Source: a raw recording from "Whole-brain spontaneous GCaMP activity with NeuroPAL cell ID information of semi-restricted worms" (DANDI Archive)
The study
The authors image nearly all head neurons of young adult C. elegans in 3D, track the nuclei and identify the neurons from NeuroPAL colours taken in a separate image, to study how spontaneous activity is distributed over identified neurons.

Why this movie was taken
It is one of several recordings, each from a different worm, collected as a dataset; it was not chosen for what it shows and may be uneventful. Worm 231013_01 (NeuroPAL strain KDK92) is semi-restricted in a microfluidic device, with no stimulus. Left panel: GCaMP in neuronal nuclei, brighter when calcium rises. Right panel: the same field in the red channel, TagRFP-T, a calcium-insensitive reference for nuclear position and movement. Spinning-disk confocal; each frame is a maximum projection of 25 planes 1.5 µm apart, smoothed by 0.8 px, so depth is lost and nuclei can overlap. Pixels are 0.32 µm. The clip has 200 frames, about 0.6 s apart, from 0 to 119.2 s; it is an excerpt (raw frames 804-1003 of 1645). Contrast is fixed separately for each panel, gamma 0.7. Motion and bleaching are not corrected. The view may be rotated or mirrored, and no neurons are labelled.

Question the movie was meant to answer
Without a stimulus, which head nuclei, if any, change in GCaMP brightness, when, and can such changes be told apart from movement using the red channel?

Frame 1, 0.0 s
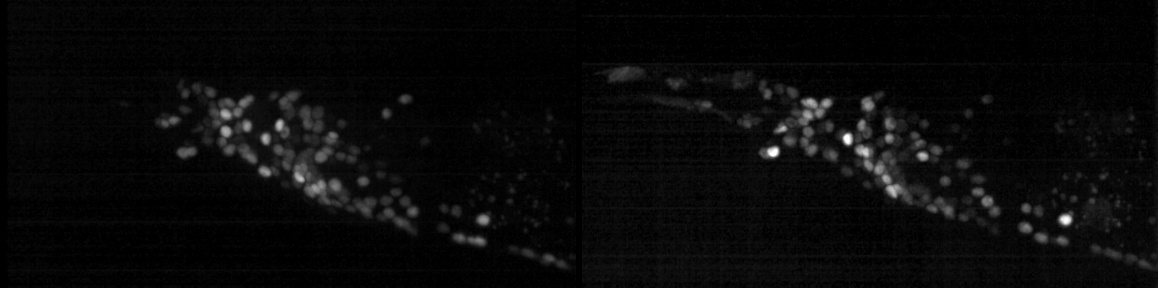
The worm's head ganglia form a compact brain, with neuronal cell bodies packed around the nerve ring, the neuropil where most synapses lie. The sparser zone between the foremost cluster and the larger group behind it probably marks the ring, and a single file of nuclei trails away as the retrovesicular ganglion and ventral cord, so that edge is ventral. The nose lies ahead of the foremost cluster, where TagRFP-T alone shows faint elongated tissue. Scattered specks behind the head, present in both channels, are probably gut granule autofluorescence.

From other work, many C. elegans neurons signal with graded potentials. Depolarization opens voltage-gated calcium channels, and the rise reaches the nucleus, where GCaMP reports a slowed version of it. Even without stimulation, interneurons and motor neurons switch between coordinated states linked to forward and backward motor commands; this recording asks whether such changes arise here.

For now the network shows only a baseline. GCaMP brightness varies among nuclei, with several bright ones in the ventral ganglion region, but many, including the brilliant nucleus near the cord, are also bright in TagRFP-T, suggesting strong expression or overlap in projection. One frame cannot show which neurons are active; that requires GCaMP changes that TagRFP-T does not share.

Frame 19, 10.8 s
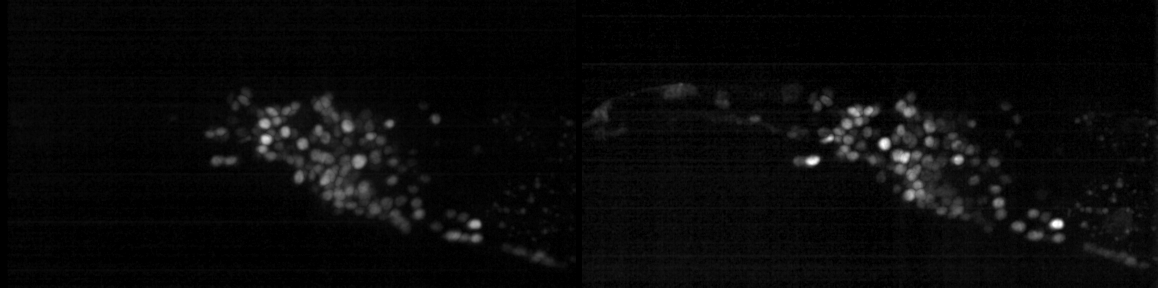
The worm pulls its head back and begins to curl its nose. After small back-and-forth shifts, from about 8 s the ganglia slide rearward by about 9 µm while the ventral cord nuclei barely move, so the neck shortens and nuclei crowd together. In TagRFP-T, the nose tissue arches and its tip comes into view bent ventrally, suggesting unequal muscle contraction combined with retraction inside the channel. This is not whole-body displacement.

Two neurons probably raise their calcium around this movement. A dorsal nucleus more than doubles its GCaMP from about 5 s to 9.6 s, with little TagRFP-T change. One neuron behind the presumed nerve ring climbs from about 6 s and stands out by 10.8 s, although its TagRFP-T is too dim to be a strong control. Both rises start before the sustained pull, so they are not simply its consequence. Several ventral ganglion nuclei instead lose GCaMP brightness, while TagRFP-T neighbours there stay fairly bright. Opposite changes fit a switch in motor state, since other work shows interneurons for backward movement becoming active as forward-linked ones fall silent. Here that is a guess, because no cell is identified, and compression could shift overlaps in projection.

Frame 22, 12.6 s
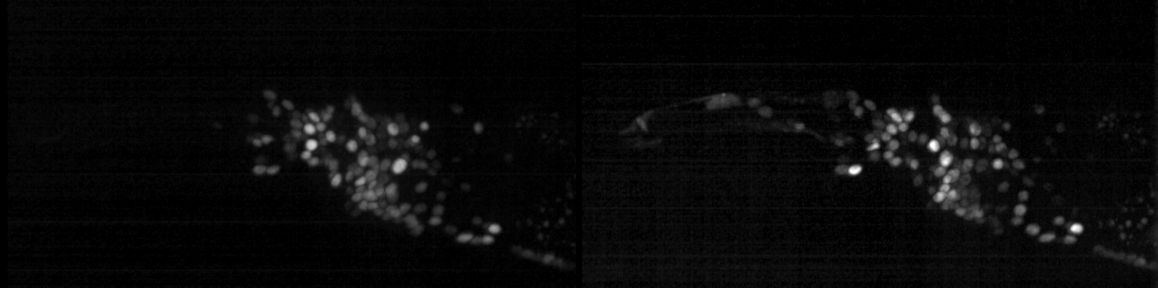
The worm is still pulling its head back, and the body now follows. The ganglia and nose tip slide rearward together, fastest after 11.4 s. The cord nuclei, nearly still earlier, now move the same way but less than half as far, so body translation has joined the shortening. The shortening lies mostly between the nerve ring and the cord, while spacing within the front of the head holds. By 12.6 s neighbouring nuclei have changed their overlaps, probably because the head is also bending or rolling.

The neuron behind the presumed ring keeps its calcium high: its nucleus brightens further in GCaMP by 11.4 s and stays bright as it travels, while its TagRFP-T remains dim. This strengthens the case for real depolarization rather than movement. Its timing fits a neuron of the backward motor circuit, such as AVA, AVE or RIM in other work, but that identity is a guess and the movie cannot show whether it drives the retraction or reports it. The other nuclei show no equally clear change specific to GCaMP.

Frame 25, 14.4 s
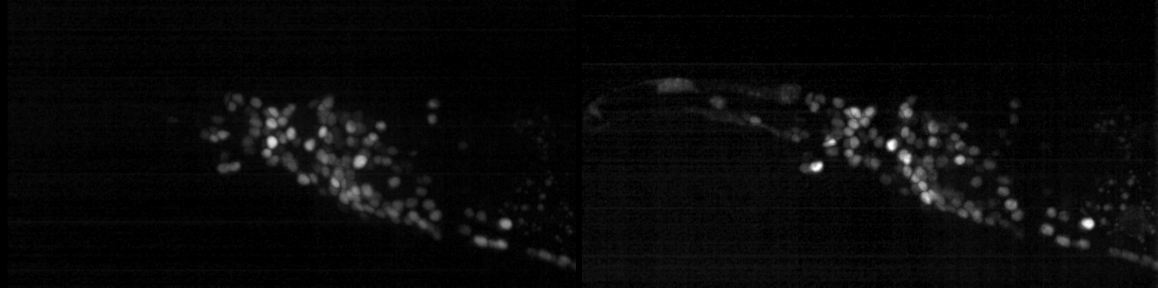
The worm reverses its retraction and stretches its head forward again. The ganglia and nose tip advance, faster with each frame, while the cord nuclei barely move at first and then slide rearward after 13.2 s. Opposite movement at the two ends means the neck is lengthening, not that the whole body is advancing. *C. elegans* body-wall muscles run lengthwise, so this extension probably reflects their relaxation as internal pressure and elastic cuticle restore length; an unfolding bend in depth could contribute. The nose stays bent ventrally. Two isolated nuclei behind the dorsal ganglia advance by different amounts and become aligned, suggesting that the head also rolls.

The neuron behind the presumed ring keeps its calcium elevated, but its GCaMP begins to fade by 13.8 s, without a comparable TagRFP-T loss at that site. Falling activity would fit the end of a retraction-linked state, although changing overlap could contribute and GCaMP lags the voltage. The fading starts after extension has begun, so it cannot establish cause.

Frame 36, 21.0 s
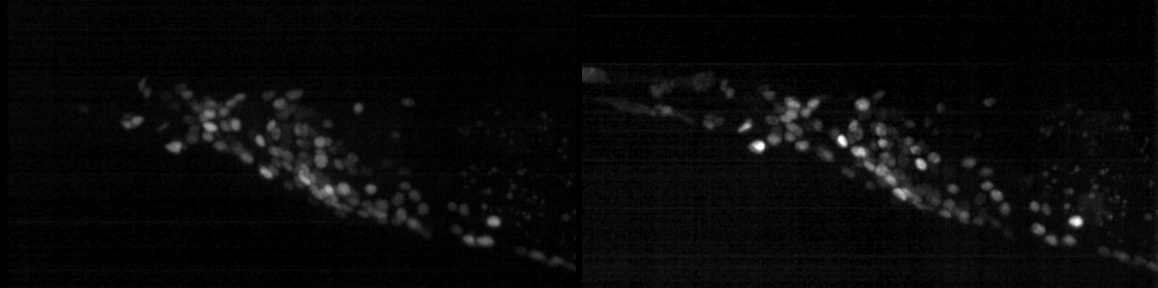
The worm keeps stretching its neck, and at the end its body joins the advance. The head ganglia move forward in steps, with pauses near 16-17 s and 18 s, while the cord nuclei stay nearly still until 19.8 s and then shift forward too. The ganglia travel about 17 µm overall but the cord nuclei only about 3 µm, so nuclei crowded during retraction spread apart again. This fits continued relaxation and elastic recoil of the body wall, with a small forward translation by 21 s. The nose tip leaves view, so its bend can no longer be followed. The two isolated dorsal nuclei, briefly aligned, separate steadily, one moving with the head and the other lagging, as expected if they lie at different depths in a head that rolls or bends.

The neuron behind the presumed ring loses its high calcium: its GCaMP declines over the first few seconds towards its neighbours' level. This strengthens the link to the retraction episode, though one episode cannot establish it. The foremost ganglion dims in both channels, so that is not evidence of lower activity.

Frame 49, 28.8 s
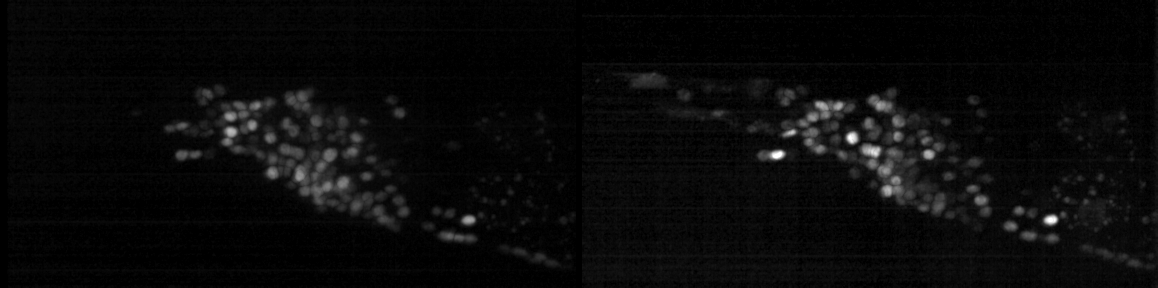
The worm's body keeps advancing while its head stops, and then the head snaps back, so the neck shortens again. The ganglia creep forward with the cord nuclei until about 23 s and then stall, but the cord nuclei travel about 8-9 µm in total, fastest at first. Body-wall force probably pushes the body up behind a held head. Between 27.6 and 28.8 s the foremost nuclei jump rearward about 8 µm, those behind the presumed ring about 7 µm, ventral ganglion nuclei about half as far, and cord nuclei hardly at all. This gradient fits a rapid lengthwise contraction rather than whole-body reversal. The two dorsal nuclei converge again as the neck shortens, so length change may explain their earlier alignment better than the roll I proposed.

No neuron shows a clear rise in GCaMP alone. The bright nucleus behind the ring in TagRFP-T is not similarly prominent in GCaMP. Because GCaMP lags and motion during the stack distorts nuclei, this second retraction is too recent to test the earlier link.

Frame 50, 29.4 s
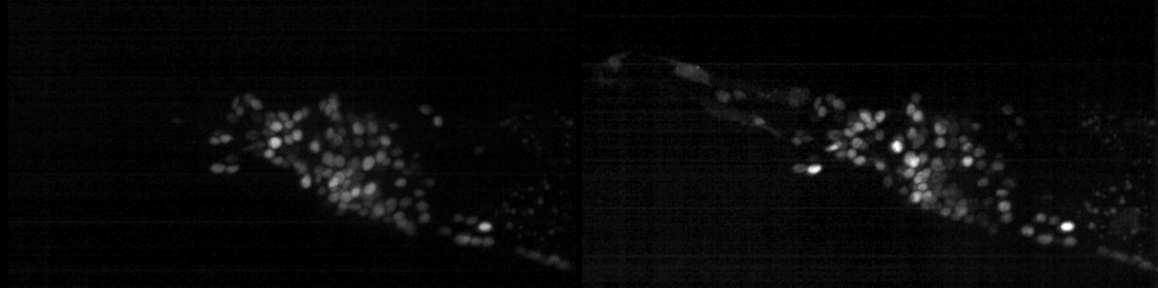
The second retraction accelerates and begins to pull the body back with it. In 0.6 s the nuclei around the presumed nerve ring travel rearward about 14 µm, the foremost nucleus about 12 µm, the ventral ganglion about 10 µm and the cord nuclei about 5 µm. The neck is therefore still shortening, but the cord, almost still a moment ago, has joined the movement, as it did during the first retraction. Simultaneous shortening of body-wall muscles along the neck, with force passed to the trunk through the cuticle, would explain this gradient. In TagRFP-T, the nose reappears as an arch with its tip bent ventrally, so this posture recurs, probably from uneven muscle tension or buckling against the device.

No nucleus brightens clearly in GCaMP alone; the nucleus brightest in TagRFP-T behind the ring remains ordinary in GCaMP. Nuclear calcium may simply lag so fast a movement, so the earlier link to retraction remains untested.

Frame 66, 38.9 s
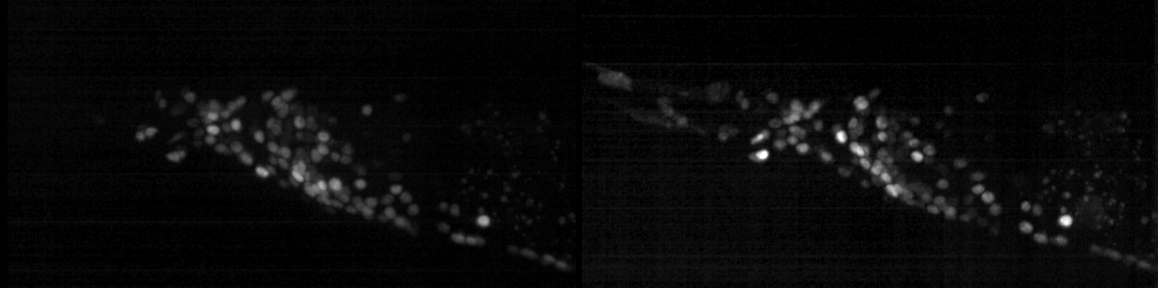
The worm finishes its second retraction as a whole-body slide, then stretches its neck again. Until about 32 s the ganglia and cord nuclei move rearward together by roughly 6-8 µm, so shortening has stopped and the trunk is carrying a shortened head backward. The ganglia then reverse, fastest by 34 s, and advance about 23-26 µm, while the cord nuclei recover only about 8 µm, half of it after 37 s. Relaxing neck muscles and elastic recoil probably lead, with the body following. The ventral ganglion draws out into a thinner chain and the paired dorsal nuclei separate again, supporting length change over roll as the cause of their alignment. The arched nose extends out of view.

No neuron behind the presumed ring shows the sustained, GCaMP-only rise seen in the first retraction, although enough time has now passed. That weakens a simple link to retraction, unless overlap hides the cell. A few ventral ganglion nuclei look slightly brighter in GCaMP late on, but crowding and changing overlap leave this uncertain.

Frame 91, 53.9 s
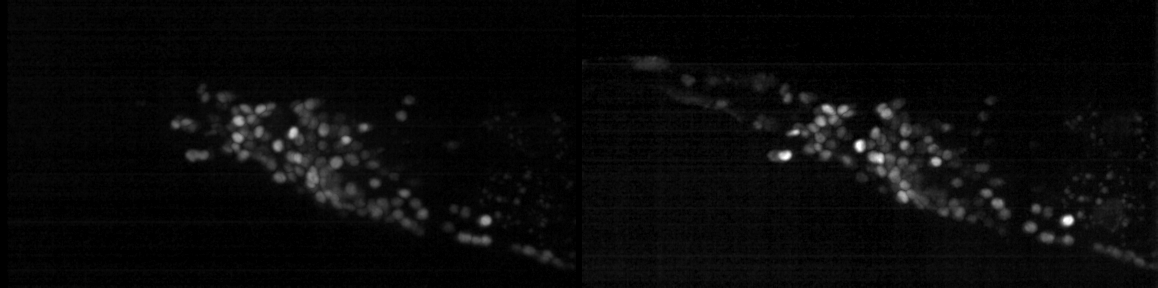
Several head neurons raise their calcium while the worm makes repeated small extensions and retractions instead of returning to full stretch. A nucleus just behind and dorsal to the presumed ring brightens in GCaMP from about 43 s and has roughly tripled by 50-54 s. A second, further back, rises from about 46 s and peaks near 53 s, and the nucleus brightest in TagRFP-T recovers some GCaMP too. TagRFP-T changes far less at these sites. Ventral ganglion nuclei fade in GCaMP instead, while TagRFP-T nearby stays bright. This resembles the opposite changes near 10.8 s, but the strongest risers are different nuclei: the earlier neuron brightens only slightly. One ventral nucleus just behind the ring also begins a slow GCaMP climb from about 48-50 s.

The ganglia slide rearward about 13-16 µm from 40.1 to 41.9 s, recover 9-10 µm by 43.7 s, then swing back and forth by 5-12 µm every few seconds. The cord nuclei move much less, shifting forward overall until 46.1 s before returning. Neck length is therefore changing, probably through alternating muscle tension and elastic recoil, and the ventrally arched nose comes into view in several shortened phases. The calcium rises continue through several such swings, so neither one retraction nor one extension explains them.

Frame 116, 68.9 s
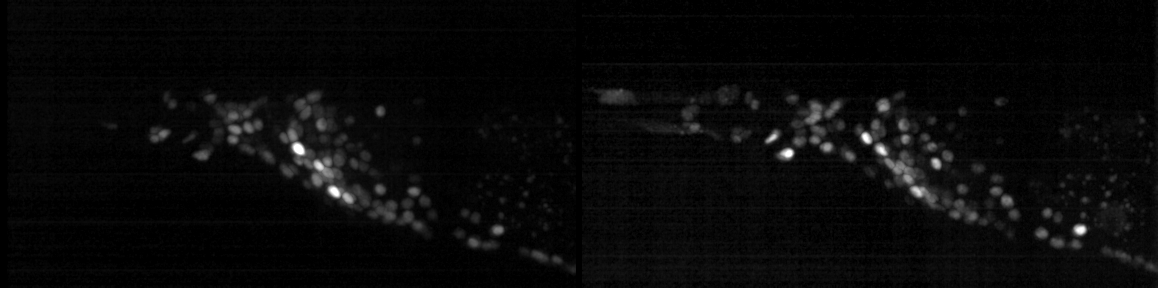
A group of ventral neurons raises its calcium with staggered time courses, the clearest neural event so far. One nucleus in the ventral chain just behind the presumed ring, already climbing slowly, brightens steeply in GCaMP from about 54 s and reaches the top of the display range by 57.5 s. A second, further back, starts near 56 s and levels off by about 63 s. A third also begins near 57 s but climbs slowly, steepest around 64-68 s, with a neighbour behind it beginning to brighten. TagRFP-T at these sites shows no comparable increases.

Meanwhile the two nuclei that stood out at 53.9 s lose most of their extra GCaMP within about 5 s, starting as the first ventral neuron takes off, without a comparable TagRFP-T loss. Opposite changes again fit a switch in network state. Because the second and third neurons start almost together and differ mainly in speed, they could be recruited through synapses or gap junctions, or respond differently to a shared input.

The worm meanwhile slides back and forth by up to about 10 µm, its neck slightly longer at the end and its ventral chain drawn out. The activity persists through both directions, so movement alone cannot explain it. Without identities, its motor role remains a guess.

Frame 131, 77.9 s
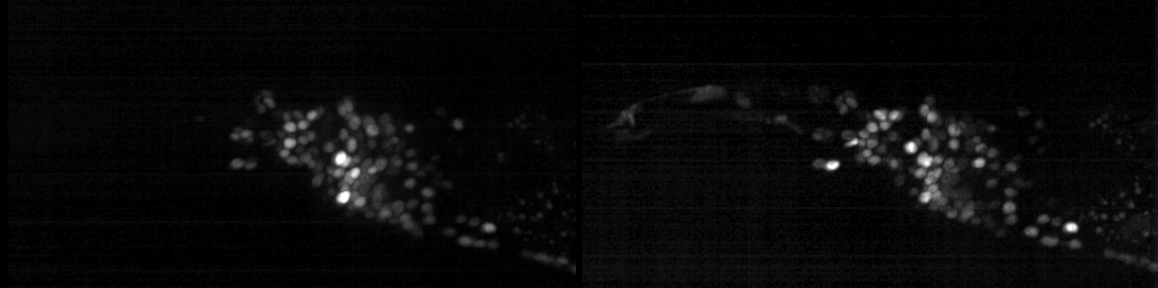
The worm first moves forward as a unit, then strongly retracts its head while the ventral neurons' calcium stays high. Until 73.1 s the ganglia and cord nuclei advance together by about 5-7 µm, so the trunk is translating with little change in neck length. A small retraction near 74 s reverses within 2 s, and the ganglia then slide rearward about 18-20 µm between 76.1 and 77.9 s, fastest before 77.3 s, while the cord nuclei slip back only 3-4 µm. Lengthwise muscle contraction probably shortens the neck again, and the ventrally arched nose reappears with it.

The first and third ventral neurons to activate remain the brightest in GCaMP through both movements, without matching TagRFP-T increases. The second stays moderately bright. The third's neighbour does not keep brightening, so recruitment there may have stalled. Sustained depolarization is more likely than a movement artefact. This retraction has neither quenched the ventral group nor clearly activated the opposing neurons, weakening a simple forward-versus-retraction interpretation, although GCaMP could lag the latest movement.

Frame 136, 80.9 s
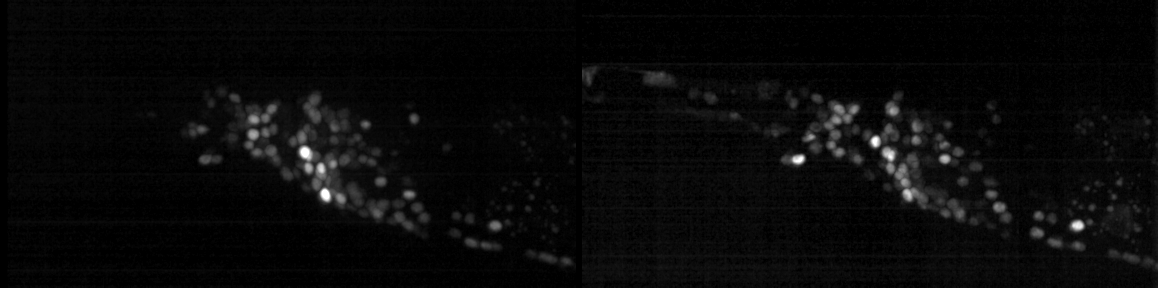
The worm ends its retraction and stretches its neck again while the ventral neurons stay active. The ganglia slide back another 3-4 µm by 78.5 s, then advance in uneven steps. From there, the foremost nuclei travel about 14 µm, those just behind the presumed ring about 15 µm and the third activated ventral neuron about 9 µm, while the cord nuclei barely move. The neck is therefore lengthening and the ventral chain drawing out, probably as body-wall muscles relax and the cuticle recoils. The ventral arch of the nose flattens as the tip nears the edge of view, again tying that posture to shortening.

The first and third ventral neurons remain brightest in GCaMP through this reversal, and the second stays moderate, with no matching TagRFP-T change. About 3 s after the fast retraction, no opposing neuron has risen, so indicator lag is a less convincing explanation for its absence. Sustained depolarization probably outlasts individual head movements, perhaps reflecting a slower network state. A neighbour beside the second neuron brightens slightly, with TagRFP-T there unchanged; the rise is small enough that shifting overlap could still contribute.

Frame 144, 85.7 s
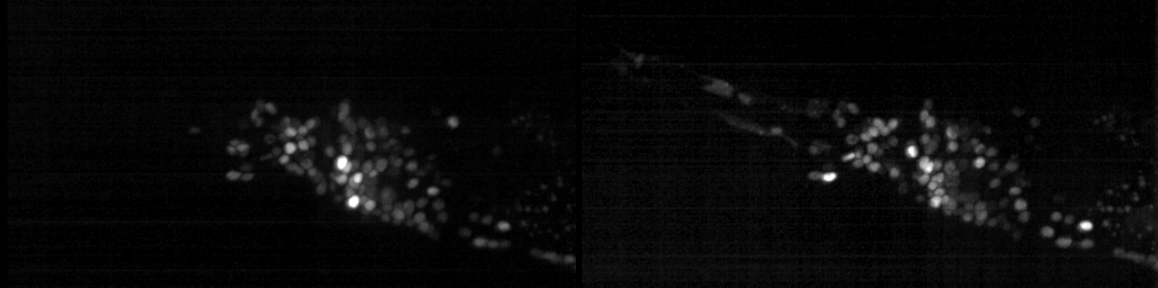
The worm finishes its stretch and then shortens its neck again, while the ventral neurons keep their high calcium. By 82.7 s the ganglia around the presumed nerve ring advance another 11 µm, and the cord nuclei about 3 µm. The ganglia then reverse, slowly at first, and slide back 21-22 µm. The third activated ventral neuron moves back about 14 µm and the cord nuclei only about 5 µm, barely moving at the end. This gradient again fits lengthwise body-wall contraction pulling partly on the trunk. The nose tip returns looking nearly straight, without the earlier clear ventral arch, so shortening probably does not require that posture.

The first and third ventral neurons remain brightest in GCaMP through both directions, without matching TagRFP-T changes, and the second stays moderate. The neighbour beside it peaks near 82 s and subsides by 84.5 s, with TagRFP-T changing much less, so this is probably a small, brief calcium rise rather than overlap alone. No opposing neuron clearly activates. About 29 s after onset, the ventral state has outlasted several stretch-retraction cycles, favouring a slower network state over a signal for each head movement.

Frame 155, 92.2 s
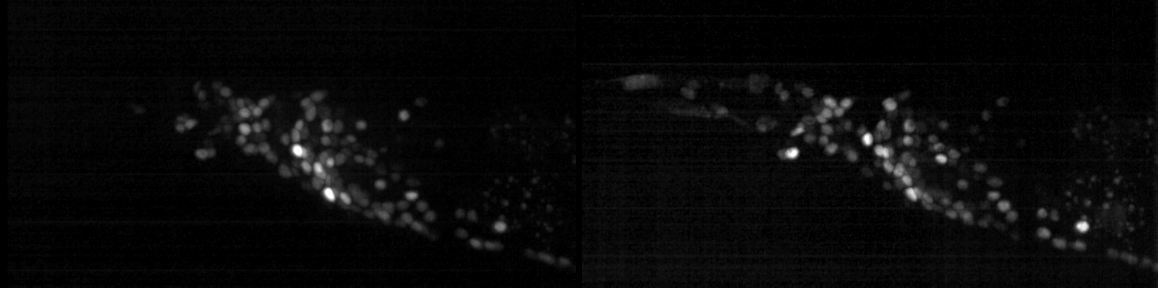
The worm holds its neck short, bends its nose ventrally, then stretches again. The head ganglia shift by only a few micrometres until 89.8 s, while the cord nuclei push forward about 3 µm by 88.1 s, slightly compressing the neck behind a held head. The almost straight nose then swings ventrally, mostly within 0.6 s, and its arch persists. Because the ganglia barely move during this swing, bending and neck shortening can be separated. Unequal dorsal and ventral head-muscle tension is a likely cause, though buckling against the device remains possible.

From 89.8 s the neurons around the presumed ring advance about 15-16 µm and the third ventral neuron about 6 µm, while the cord nuclei slip back 2-3 µm. These opposite movements again indicate neck lengthening.

The first and third ventral neurons stay brightest in GCaMP throughout, so their activity does not follow the nose bend either, though both sit at the top of the display range and small changes cannot be read. The neighbour beside the second neuron brightens again near 87-88 s, now with the neck short, then fades. No opposing neuron clearly rises.

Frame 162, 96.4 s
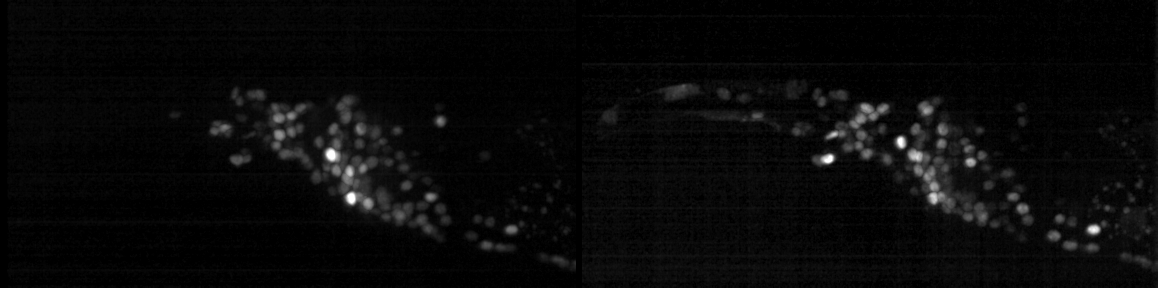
The worm barely extends further before retracting its head again, so this stretch is small and short. The neurons around the presumed ring advance only about 2 µm by 93.4 s, then slide rearward about 13 µm, two-fifths of it between 95.2 and 95.8 s. The third ventral neuron moves back about 7 µm, but the cord nuclei only about 4 µm, mostly before the head accelerates. The trunk therefore slips first, and the neck then shortens quickly, probably through renewed lengthwise body-wall contraction. The nose tip returns with a clear ventral arch, perhaps because the bend set up around 89 s has been held.

The first and third ventral neurons remain brightest in GCaMP, and the second stays moderate. No opposing neuron clearly rises during this retraction. About 40 s after onset, this again suggests a sustained network state, with head movements running faster than its calcium changes.

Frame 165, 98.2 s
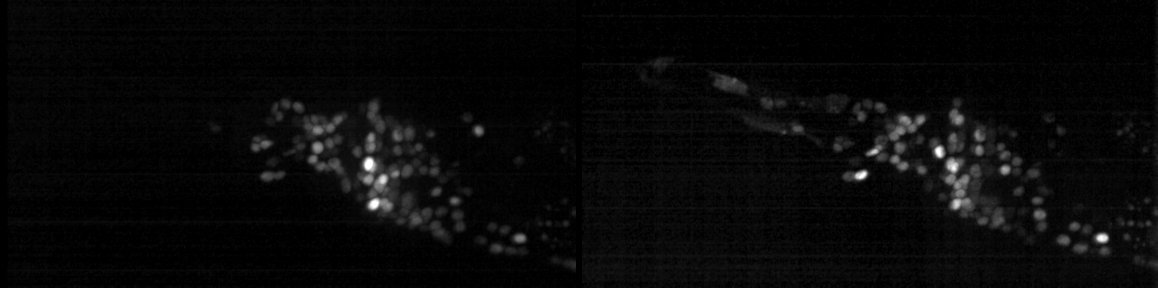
The worm keeps shortening its neck while its ventral nose bend is released. Nuclei around the presumed ring slide rearward another 10-12 µm, about half of it in the first 0.6 s, then slow. The third ventral neuron moves back about 7 µm and the cord nuclei only about 2 µm, as expected if lengthwise muscle contraction compresses the neck against a nearly stationary trunk.

Meanwhile, the nose tip swings dorsally, most strongly between 97.0 and 97.6 s, so the arch opens into a nearly straight nose while the ganglia shift slightly ventrally. Ventral head muscles probably relax, or dorsal ones contract, though contact with the device could also turn the nose. The bend formed around 89 s therefore ends during retraction, further evidence that bending and shortening can be separated.

The first and third ventral neurons remain brightest in GCaMP, and the second brightens slightly. The dorsal nucleus that stood out at 53.9 s also gains GCaMP modestly by 98.2 s with TagRFP-T unchanged, reaching about half its earlier peak. The sustained ventral state has thus survived another retraction and a reversal of nose bending, and a cell from the opposing group may be stirring beside it.

